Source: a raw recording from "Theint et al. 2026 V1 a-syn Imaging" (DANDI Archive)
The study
Lewy body dementias involve alpha-synuclein aggregates in cortical neurons and impaired visual perception. The authors injected primary visual cortex (V1) of Thy1-jRGECO1a mice with alpha-synuclein pre-formed fibrils, which seed aggregates, or a control solution, and imaged the mice awake through a cranial window over the following months.

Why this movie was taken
It is one of many recordings of spontaneous and visually evoked activity. Mouse 698, awake and head-fixed before a black screen, 5 months after injection; the file does not say which injection it got. Upper layers of V1, depth not stated. Left: fluorescence of the red calcium indicator jRGECO1a, which brightens when neurons and their processes fire; it does not report aggregates. Right: same field, dF/F against each pixel's 30th percentile in this clip, black 0% to white +60%; faint flickering grain is photon noise. The clip covers 59.6 s of a longer recording, 150 frames 0.4 s apart, each the average of four raw frames. Frames were rigidly aligned; motion in depth and bleaching are uncorrected. Pixels are 1.1 µm. It was not chosen for its content and may be uneventful.

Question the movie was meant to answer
What spontaneous calcium activity, if any, occurs in this field, where and when?

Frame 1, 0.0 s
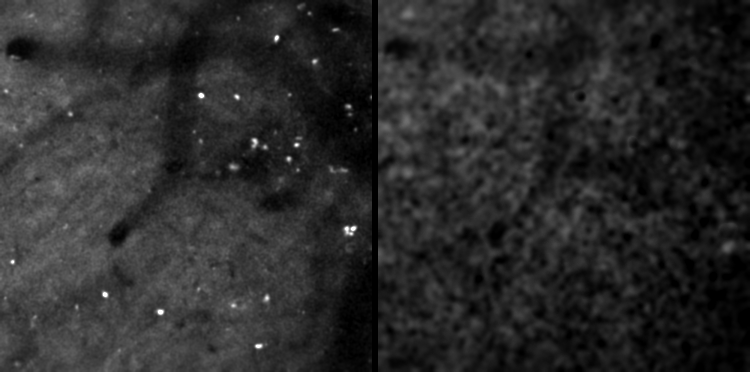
The tissue is the upper layers of visual cortex in an awake mouse, and most of what fills this field is neuropil: a felt of dendrites, axons and synapses from excitatory neurons expressing jRGECO1a under the Thy1 promoter. When these processes fire, calcium enters through voltage-gated channels and synaptic receptors, binds the indicator and brightens it, then is pumped out; in Thy1-jRGECO1a cortex the signal halves in roughly 110 to 180 ms [PMC6181368]. Cell bodies are almost absent from the fibrous texture. One possible exception is a small ring beside a bright punctum, low in the field. The plane therefore probably lies in or near layer 1, where apical tufts of deeper pyramidal cells meet long-range axons. Blood vessels carry no indicator and absorb light, leaving a dark branching trunk and its shadow. The compact bright spots barely register in dF/F, so they are not firing strongly now; they are probably lipofuscin or indicator trapped in lysosomes, which is known for jRGECO1a [PMC4846379], and cannot be read as alpha-synuclein.

With a black screen, the recording asks what activity the circuit generates itself. At this moment the neuropil is about 12% above its own baseline, most evidently across the tissue left of the vessel trunk, with no discrete dendrite or soma lit. This may be shared input or the tail of earlier activity. A small depth shift cannot be excluded from one frame.

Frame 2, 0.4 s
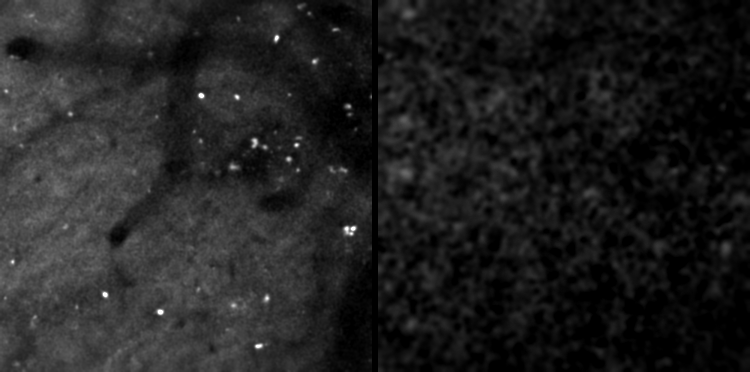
The neuropil's shared elevation is fading: within 0.4 s dF/F falls by about half across nearly the whole field, and the tissue left of the vessel trunk keeps only a faint excess. If the elevation was calcium, fewer dendrites and axons are now firing together, and pumps and exchangers are clearing the ion as jRGECO1a releases it, which would suit a drop this quick. Bleaching is too slow to explain it. Brain movement is a weaker explanation, because the tissue shows no matching displacement. A bright punctum and the vessel openings looked dark in dF/F at 0.0 s only because they carry little or no working indicator and stayed flat while the neuropil around them was raised.

Two small patches near the left edge stay above baseline in both frames while the neuropil around them dims, so they stand out more than before. They may be local processes or a cell just out of focus holding calcium longer, but two frames cannot establish that. No neuron has visibly begun a new transient.

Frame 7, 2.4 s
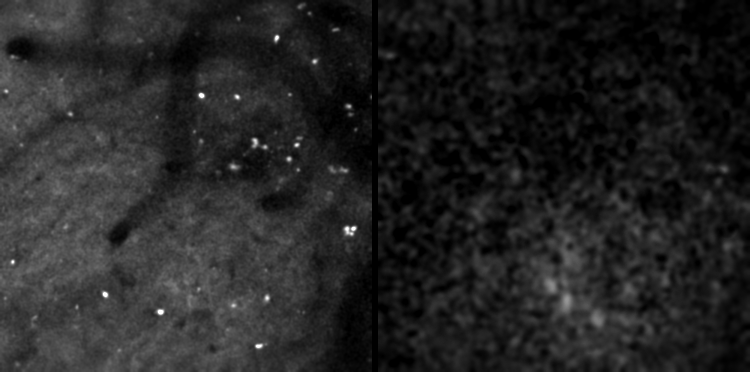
A local group of processes in the neuropil has begun a calcium transient, the clearest spontaneous event so far. The two patches near the left edge outlasted the neuropil around them, standing about 11 to 15% above it at 0.8 s, and faded by 1.2 s. They were therefore brief local sources, each active for around a second. A faint rise returned across the lower field by 2.0 s. By 2.4 s, within one 0.4 s step, the neuropil below the vessel trunk brightens, with three compact hotspots in a slanting row inside a broad, weaker halo.

The hotspots do not sit on the stable bright puncta, and neither puncta nor vessel edges change with them, so calcium explains this better than movement. Probably synaptic input is driving part of an apical tuft, or several neighbouring tufts, with the hotspots as dendrite segments in focus and the halo as thinner dendrites, axons and out-of-focus processes. Small cell bodies just outside the plane remain possible. The upper field stays quiet, so the recruitment is local.

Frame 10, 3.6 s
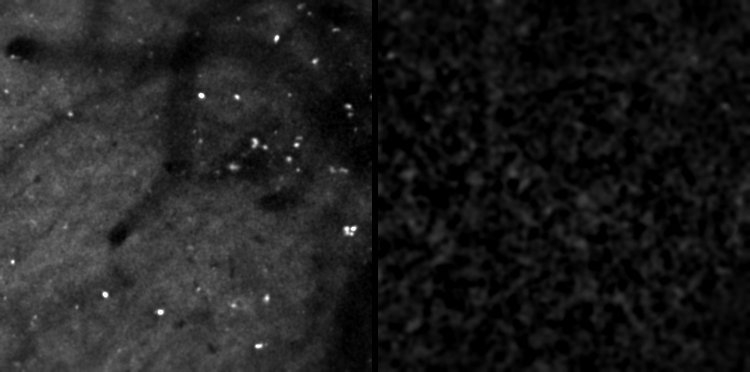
The local event at 2.4 s grew into a wider wave of neuropil activity, and the circuit has now fallen quiet. At 2.8 s the calcium halo spread across the lower field and into the tissue left of the vessel trunk. Within it, the uppermost hotspot had already sunk into a diffuse arc, the middle one was weakening and the lowest persisted, while two new compact sources appeared, one on either side. Separate processes therefore fired in staggered order, rather than one tuft lighting as a unit. By 3.2 s all the sources were fading together, the lowest hotspot and the right-hand source most visible, and by 3.6 s almost nothing stands above noise.

Probably a brief volley of shared input reached many thin dendrites and axons, and a few responded strongly before calcium was cleared. Bright puncta within the halo stayed near baseline and the vessels held still, though a slight depth shift could add to the broad component.

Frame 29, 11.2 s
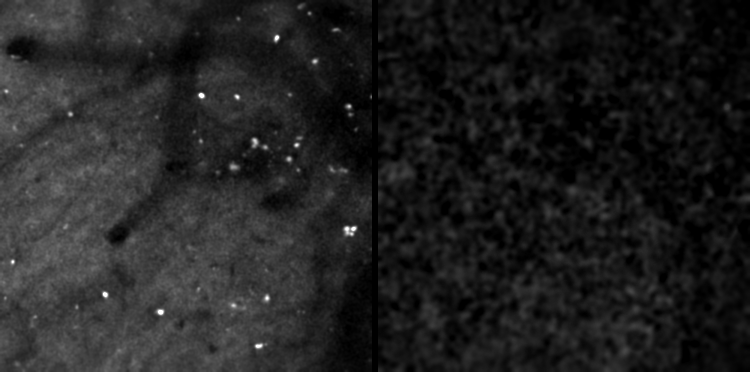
The circuit is producing sparse, brief events separated by quiet, and after a second, weaker volley it is settling again. Most of the neuropil stayed near baseline from 4.8 to 8.8 s. The exception came at 6.0 to 6.8 s, when two compact sources fired near the lower edge, about 20% above their quiet neighbours, and were gone by 7.2 s. A few dendrites or axons can evidently fire without the surrounding felt joining in. The tissue also moved at that moment: puncta near the right margin shifted and the dim tissue there brightened, so the rise on that side cannot be read as firing.

By 10.0 s calcium had risen across the neuropil right of and below the vessel trunk, with brighter patches low in that halo. The patches lie off the stable bright puncta, so local firing is the better reading; a separate dot near the right margin sits on a punctum and is not evidence of firing. Probably shared input again reached many fine processes, with a few responding strongly.

By 11.2 s those sources have faded, and a faint, broader elevation remains across the lower and left tissue. Puncta and texture hold still, so residual calcium or weak continuing input is more likely than movement.

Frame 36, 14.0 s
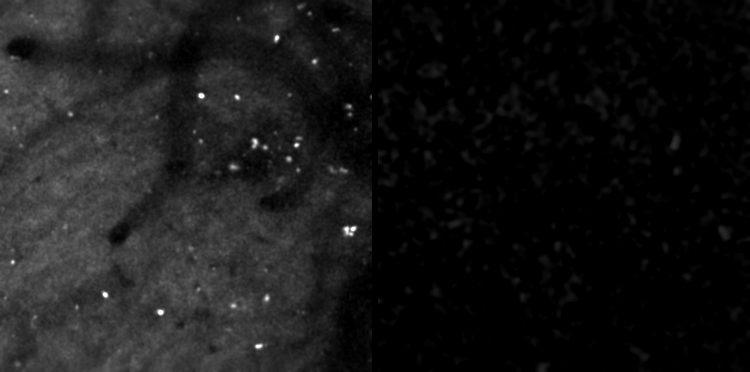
The neuropil's weak shared activity persists for about another second and then subsides. The elevation left at 11.2 s was not simply decaying: by 11.6 s calcium is slightly higher across the lower and left tissue, so weak input to many fine processes probably continued. At 12.0 s a compact patch near the lower edge stands out from this halo, away from any stable bright punctum, and at 12.4 s it weakens into a slanting streak. It is probably a few dendrites or axons firing more strongly, and it is gone by 12.8 s.

From 12.8 to 14.0 s the whole field dims step by step, until most of it is at or below baseline. Fewer active processes and calcium clearance are the simplest explanation, because the puncta and fibrous texture keep their usual shape and sharpness even at 14.0 s. The two clearest dF/F spots then coincide with stable puncta and are not evidence of firing. Below baseline does not mean without calcium: the baseline itself includes ongoing activity, so this is probably a lull shared across the field.

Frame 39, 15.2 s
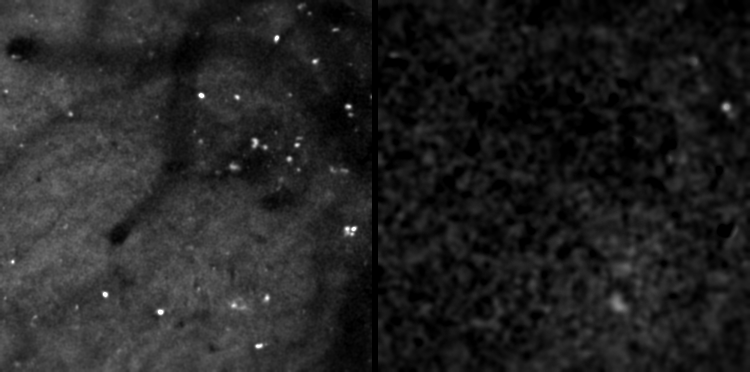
A small cell-like source low in the neuropil brightens together with a weak local halo, although the tissue is also moving. Through 14.4 and 14.8 s the whole field climbs back from its dip to near baseline with no discrete source. Then, within 0.4 s, a halo rises in the tissue below and to the right of the vessel trunk, with one compact hotspot and a fainter patch just above it.

The hotspot fills a ring about 14 µm across with a dark centre, beside a stable punctum. That shape suggests a small cell body whose nucleus excludes the indicator, with the punctum as indicator in its lysosomes. The whole profile brightens, by roughly 30%, while the punctum alone would not explain it, so this is probably a neuron firing as shared input weakly raises calcium in surrounding fine processes. The bright spot near the upper right margin coincides with a stable punctum that has changed shape, and the puncta cluster below it is distorted too. Those changes fit displacement better than activity, and the faint field-wide lift may partly reflect the same shift.

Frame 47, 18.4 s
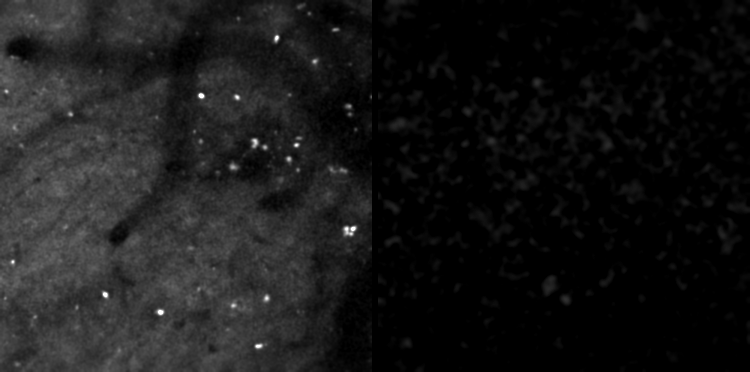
Two neighbouring sources in the neuropil below the vessel trunk fire strongly and then fall quiet. After 15.2 s the cell-like source was nearly dark by 15.6 s, so it was a short local event. A rise then appears in the upper and left tissue, peaks at 16.0 s and has largely subsided by 16.8 s; a weak halo returns at lower right by 17.2 s. These could be shifting regional input, with movement contributing at 15.6 s.

At 17.6 s two compact sources flare within one 0.4 s step, about 30% above their surroundings, and stay as bright at 18.0 s. Both show in the fluorescence, off the stable puncta, so calcium is the better reading. They lie at the places of two hotspots of the 2.4 s event, so the same elements were probably recruited again. Each is 10 to 15 µm across: thick dendrite segments, or small cell bodies just out of focus.

By 18.4 s both are only faint remnants, a fall of about 70% that fits rapid clearance of calcium once firing stopped. The whole field also drops below baseline, while puncta and vessels hold still, so this is probably a shared lull rather than a shift of the tissue.

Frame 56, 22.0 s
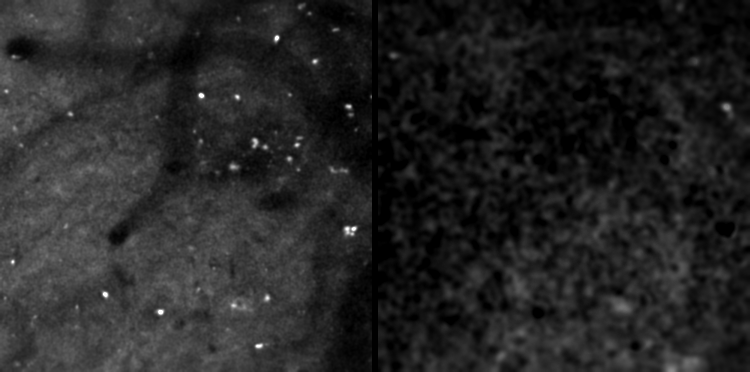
The neuropil falls briefly and deeply quiet, then begins another volley below and to the right of the vessel trunk at 22.0 s. A short streak there brightens at 19.2 s and is gone by 19.6 s, perhaps a single dendrite segment. An elevation then favours the upper tissue at 20.0 to 20.4 s and the left tissue by 20.8 s, when two small patches also appear low in the field, so input may be shifting between regions. At 21.2 s the whole field drops to about 8% below baseline and is still low at 21.6 s. Puncta keep their brightness and shape, so a field-wide pause in activity is more likely than movement.

The ring-shaped source that brightened at 15.2 s, probably a small cell body, is already faintly visible at 21.6 s and brightens as the halo rises around it at 22.0 s. It therefore begins slightly before the wider recruitment. Several puncta within the halo stay dark in dF/F, as expected of spots that carry no working indicator. Movement does return at 22.0 s, displacing puncta near the right margin, so the elevation on that side is uncertain.

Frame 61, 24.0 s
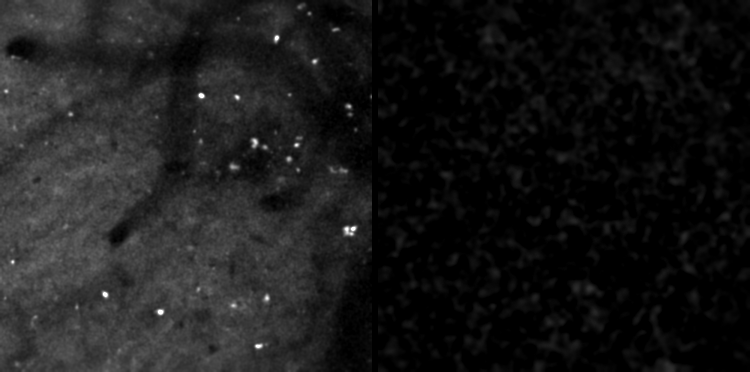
A different small source fires low in the neuropil, and a strong shared rise joins it before both subside. By 22.4 s the cell-like source of 22.0 s had nearly gone and the halo was weaker. At 22.8 s a compact source appears elsewhere, beside a stable punctum rather than on it. It peaks at 23.2 s, about 35% above its surroundings, as calcium rises across most of the field, strongest below and to the right of the vessel trunk. As at 22.0 s, a local source precedes the wider recruitment, though this does not show that it triggers it.

Puncta near the right margin are displaced through 22.8 s and still somewhat at 23.2 s, so movement may add to the rise. It does not account for the source, which lies where the tissue holds still and brightens beside an unchanged punctum. The animal may have moved or become aroused as the circuit became active, but this is a guess.

By 23.6 s the source is fading and the field-wide rise has halved, consistent with calcium clearance. At 24.0 s the field is back near its baseline and the tissue is steady again, so the end of the volley is probably real quiet.

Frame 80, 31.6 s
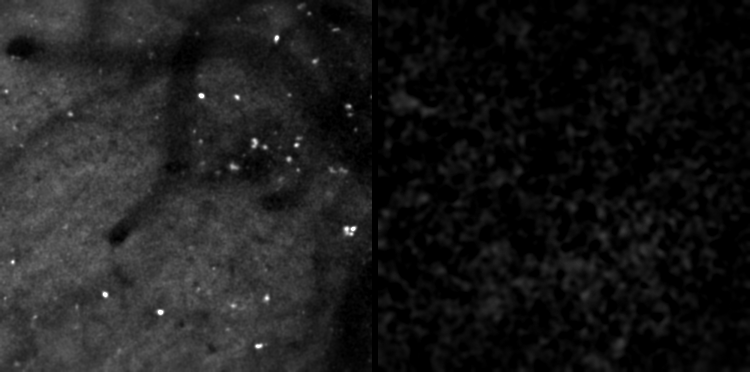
The neuropil goes about seven seconds without a volley, but single small sources still fire. The field stays low at 25.2 s, most in the lower tissue. At 25.6 s a rounded source roughly 14 µm across lights alone below the vessel trunk, over 20% above its quiet surroundings and off the stable puncta, and is mostly gone by 26.0 s. It could be a small cell body or a thick dendrite. At 27.2 s another spot brightens near the upper edge for a single frame, but it lies on a punctum and is less certain.

Broad activity remains weak. The field lifts slightly by 26.4 s, the excess favours the lower right at 28.0 and 29.2 s, and at 29.6 s it spreads over most of the field before fading by 30.4 s and dipping at 30.8 s. That is where earlier volleys recurred, so weak shared input to many fine processes is plausible, this time without strong local responses.

A small patch off the puncta near the left edge fires at 31.2 s while the field is still near baseline, and is weaker at 31.6 s as a faint halo returns low in the field. Puncta stay steady throughout, so movement explains little of this.

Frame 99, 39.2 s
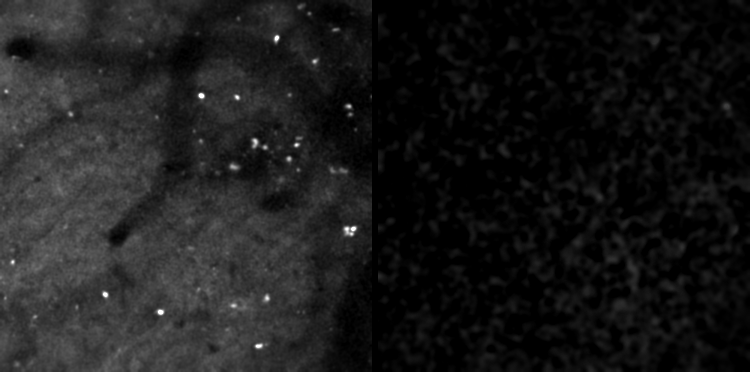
A branching group of processes below the vessel trunk fires at 36.4 s, the strongest local event of this interval. Thin forking branches light together within a halo about 150 µm across, some of it visible in the fluorescence too. Nothing precedes them at 36.0 s, and by 36.8 s they are lost, so the volley lasted well under a second. Vessels and puncta hold still, so calcium is the better reading: probably branches of one apical tuft, or several overlapping tufts, receiving one brief burst.

Before this, a broad rise at 32.0 to 32.4 s was strongest below the trunk, and the left-edge patch fired again, leaving only a trace at 32.8 s. Activity then rose across the left and lower tissue to 34.0 s and fell by 35.2 s. Weak input shared by many dendrites and axons, perhaps linked to arousal, is plausible, since the puncta show no movement. Two compact sources at the lower edge came on in turn, one from about 32.4 to 34.4 s and the other from 33.6 to 35.2 s, longer than most events here, though alignment is least reliable at the edge.

A weaker broad rise at 38.0 s has largely subsided by 39.2 s. The dot near the right margin from 36.8 s sits on a stable punctum and is not evidence of firing.

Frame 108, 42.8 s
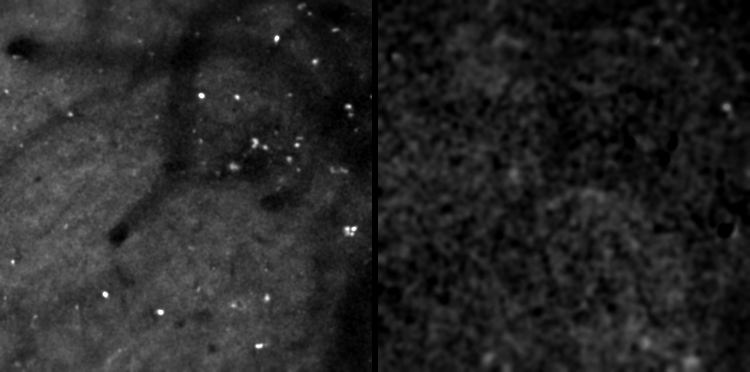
A small group of processes just below the vessel trunk fires at 39.6 to 40.4 s, peaking at 40.0 s almost alone. The source is elongated, about 20 µm long, and extends well beyond a faint punctum at its edge, so it is probably a dendrite segment or a small bundle of axons. It is lost by 40.8 s, when the whole field drops. At 41.2 s, while the field is about 5% below baseline, the ring-shaped source of 15.2 and 22.0 s brightens by itself, and it fades over the next 0.4 s. This is probably a small cell body firing during a lull in the surrounding neuropil. Its beside-the-punctum position and the steady tissue argue against movement.

By 42.0 s one compact source near the lower edge has begun to brighten, and at 42.4 s a second is bright nearer the right as dF/F rises almost everywhere. The first matches a slanting streak in the fluorescence, which favours calcium in a single process, and it weakens by 42.8 s; the second does not. A faint arc also reappears where the 40.0 s source fired, so that site was probably recruited again. Puncta near the right margin are displaced from 42.0 to 42.8 s, so movement adds to the field-wide rise and makes the right-hand source less certain.

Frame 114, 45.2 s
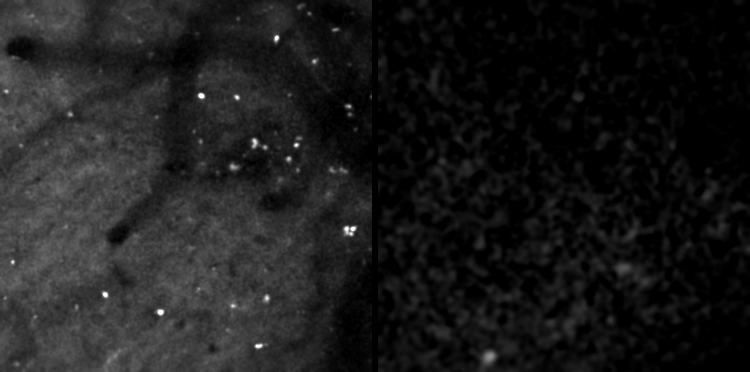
A single process low in the neuropil fires at 44.8 s and is the clearest individually resolved fibre so far. A thin, slanting streak with a brighter lower end lights largely within one 0.4 s step, in the fluorescence as well as in dF/F, while vessels and puncta hold their shape. Calcium in one dendrite or axon is therefore more likely than a fibre drifting into focus. The bright end lies where a source flared at 6.0 to 6.8 s and where the streak-matched source flared at 42.4 s, so the same process was probably recruited repeatedly. By 45.2 s the streak has nearly gone and only that end glows, still at about two thirds of its excess. That is slower than the indicator's usual decay in this mouse line [PMC6181368], so the end either kept firing for a moment or is a thicker segment that clears calcium slowly.

Before this, the arc below the vessel trunk persisted at 43.2 s as the broad elevation weakened, supporting renewed local firing there, and was fading by 43.6 s. At 45.2 s the field dims, most deeply at upper right. A patch at lower right, off the puncta, brightens where a rounded source fired at 25.6 s, so that site may be active again.

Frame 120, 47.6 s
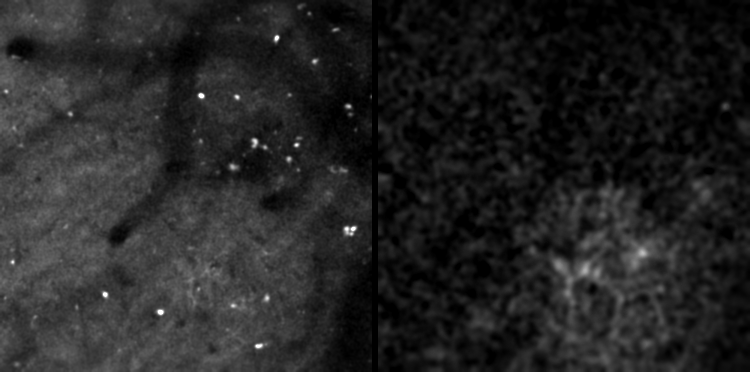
A branching arbor in the neuropil below the vessel trunk fires at 47.6 s, the clearest sign yet of which structures produce these volleys. Thin, forking branches light together within a halo roughly 140 µm across at half its peak, with brighter segments near its middle. Some also appear in the fluorescence while vessels and puncta keep their shape, so calcium entry explains this better than drift into focus. Several of these branches match those of the weaker 36.4 s event in place, so part of the same arbor was probably recruited about 11 s earlier. The arbor is probably the apical tuft of one pyramidal neuron, or a few overlapping tufts. In layer 5 neurons of awake mouse V1, tuft calcium events usually spread through the whole tuft and are closely coupled to trunk and soma [PMC6974354]. Back-propagating spikes or dendritic calcium spikes could do this; which occurred here cannot be told.

Before this, the bright end of the 44.8 s process faded by 45.6 s, the lower-right patch persisted faintly to 46.0 s, and the field dimmed almost everywhere without visible movement. The ring-shaped, cell-like source brightened from 46.4 to 46.8 s, then faded as the halo began at 47.2 s. Local firing preceded wider recruitment here without showing causation.

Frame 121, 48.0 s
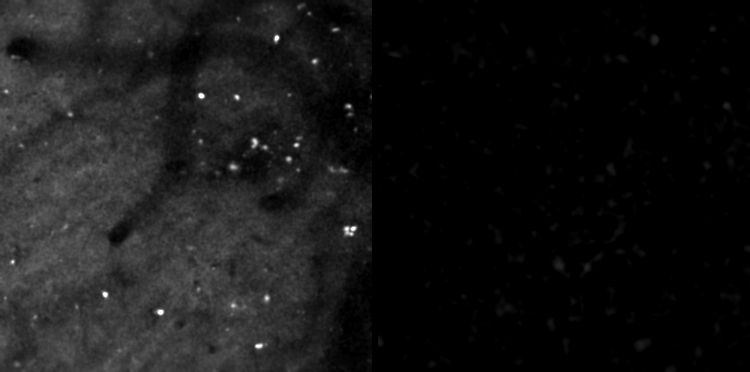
The branching arbor falls silent, or nearly so, within one 0.4 s step, so its whole volley lasted under a second from the first halo at 47.2 s. Only faint remnants mark the left and central bright segments, the latter continuing into a short oblique stretch of branch. The right-hand segment, brightest at 47.6 s, is down to the level of the grain, and the forking lower branches are lost. The arbor probably received one brief burst of calcium entry rather than sustained firing, with the ion then pumped out; thicker segments, having less membrane for their volume, may clear it more slowly.

Clearance alone can explain how fast the branches fade. Their excess over the rest of the field falls by about 80% in 0.4 s, a half-time near 0.16 s, close to the 110 to 180 ms half-decays measured in Thy1-jRGECO1a cortex [PMC6181368]. Tissue far from the arbor, which was not visibly firing, also drops, to about 5% below baseline. Puncta keep their brightness and position there, so a field-wide lull is more likely than a depth shift, although a small one cannot be excluded. Similar drops came soon after the events at 17.6, 23.2 and 40.0 s. A shared pause after activity, or brief changes in arousal, would fit, but this is a guess.

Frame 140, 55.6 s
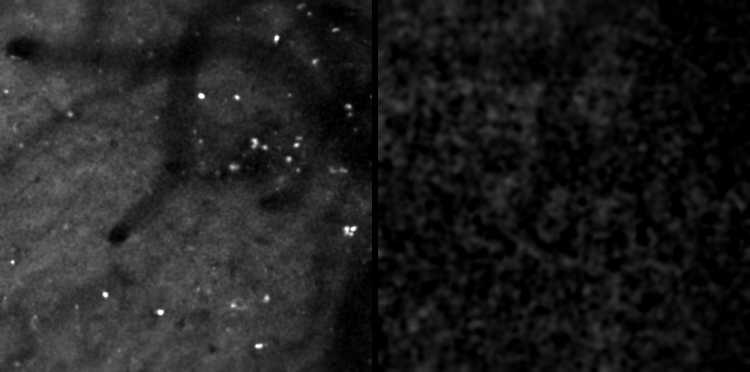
The arbor below the vessel trunk does not fire again as a whole, and the neuropil returns to weak, broad swings with small local events. By 49.2 s dF/F has risen across most of the field, most in the upper tissue and left of the trunk, while puncta near the right margin shift, so movement probably contributes. The rise collapses at 49.6 s and a second one follows at 50.4 to 51.6 s, stronger in the lower tissue, before a low at 52.0 to 52.4 s. It rebuilds unevenly from 53.6 s and by 55.6 s favours the left and central tissue. The puncta are steady at 55.6 s, so weak shared input to many dendrites and axons, perhaps linked to arousal, is the better reading there.

A compact source near the lower edge fires at 52.8 s, weakens at 53.2 s and is gone by 53.6 s. It lies where the bright end of the 44.8 s process was, so that process probably fired again, this time while the field was quiet. At 54.0 s a small forked source lights for one frame within the arbor's territory, perhaps a few of its branches alone. A faint oblique streak below the trunk at 55.6 s may be a dendrite segment, but barely exceeds the grain.

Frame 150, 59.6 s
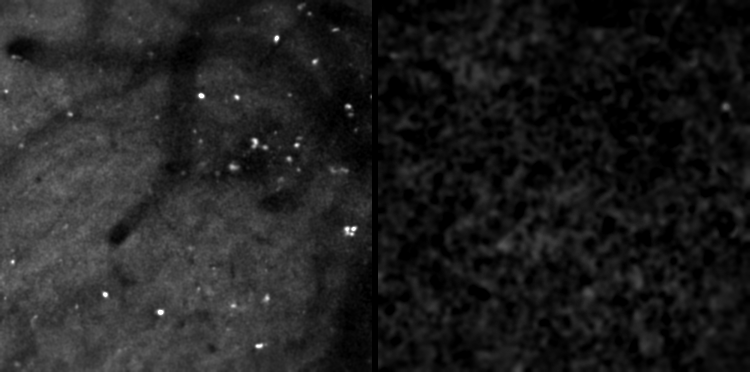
The neuropil's activity shifts between regions, and no arbor-like volley returns before the clip ends. The excess left of the vessel trunk grows by 56.4 s, as a compact source appears near the lower edge, off the obvious puncta. That source peaks at 56.8 s while the upper field dims, and it fades by 57.6 s. A separate group of processes near the lower left lights at the same time: a grainy patch some tens of micrometres across at 56.8 and 57.2 s, thinning to a faint streak by 58.0 s. Both are probably dendrites or axons firing locally, but the tissue also shifts slightly from 56.4 to 57.6 s, so the patch's edges are uncertain. The clearest remaining dot at 57.6 s sits on a stable punctum.

By 58.4 s the lower and right tissue rises while the upper left stays low. Regional input could do this, but so could tilt. At 59.6 s a faint elevation is widespread, slightly stronger below the trunk; the dot near the right margin is again a punctum.

Overall, this circuit shows sparse, brief local firing, mostly low in the field, over broad swings. Those swings mostly occur while the puncta hold still, so much of them is probably neural. None of it reveals which injection the mouse received.

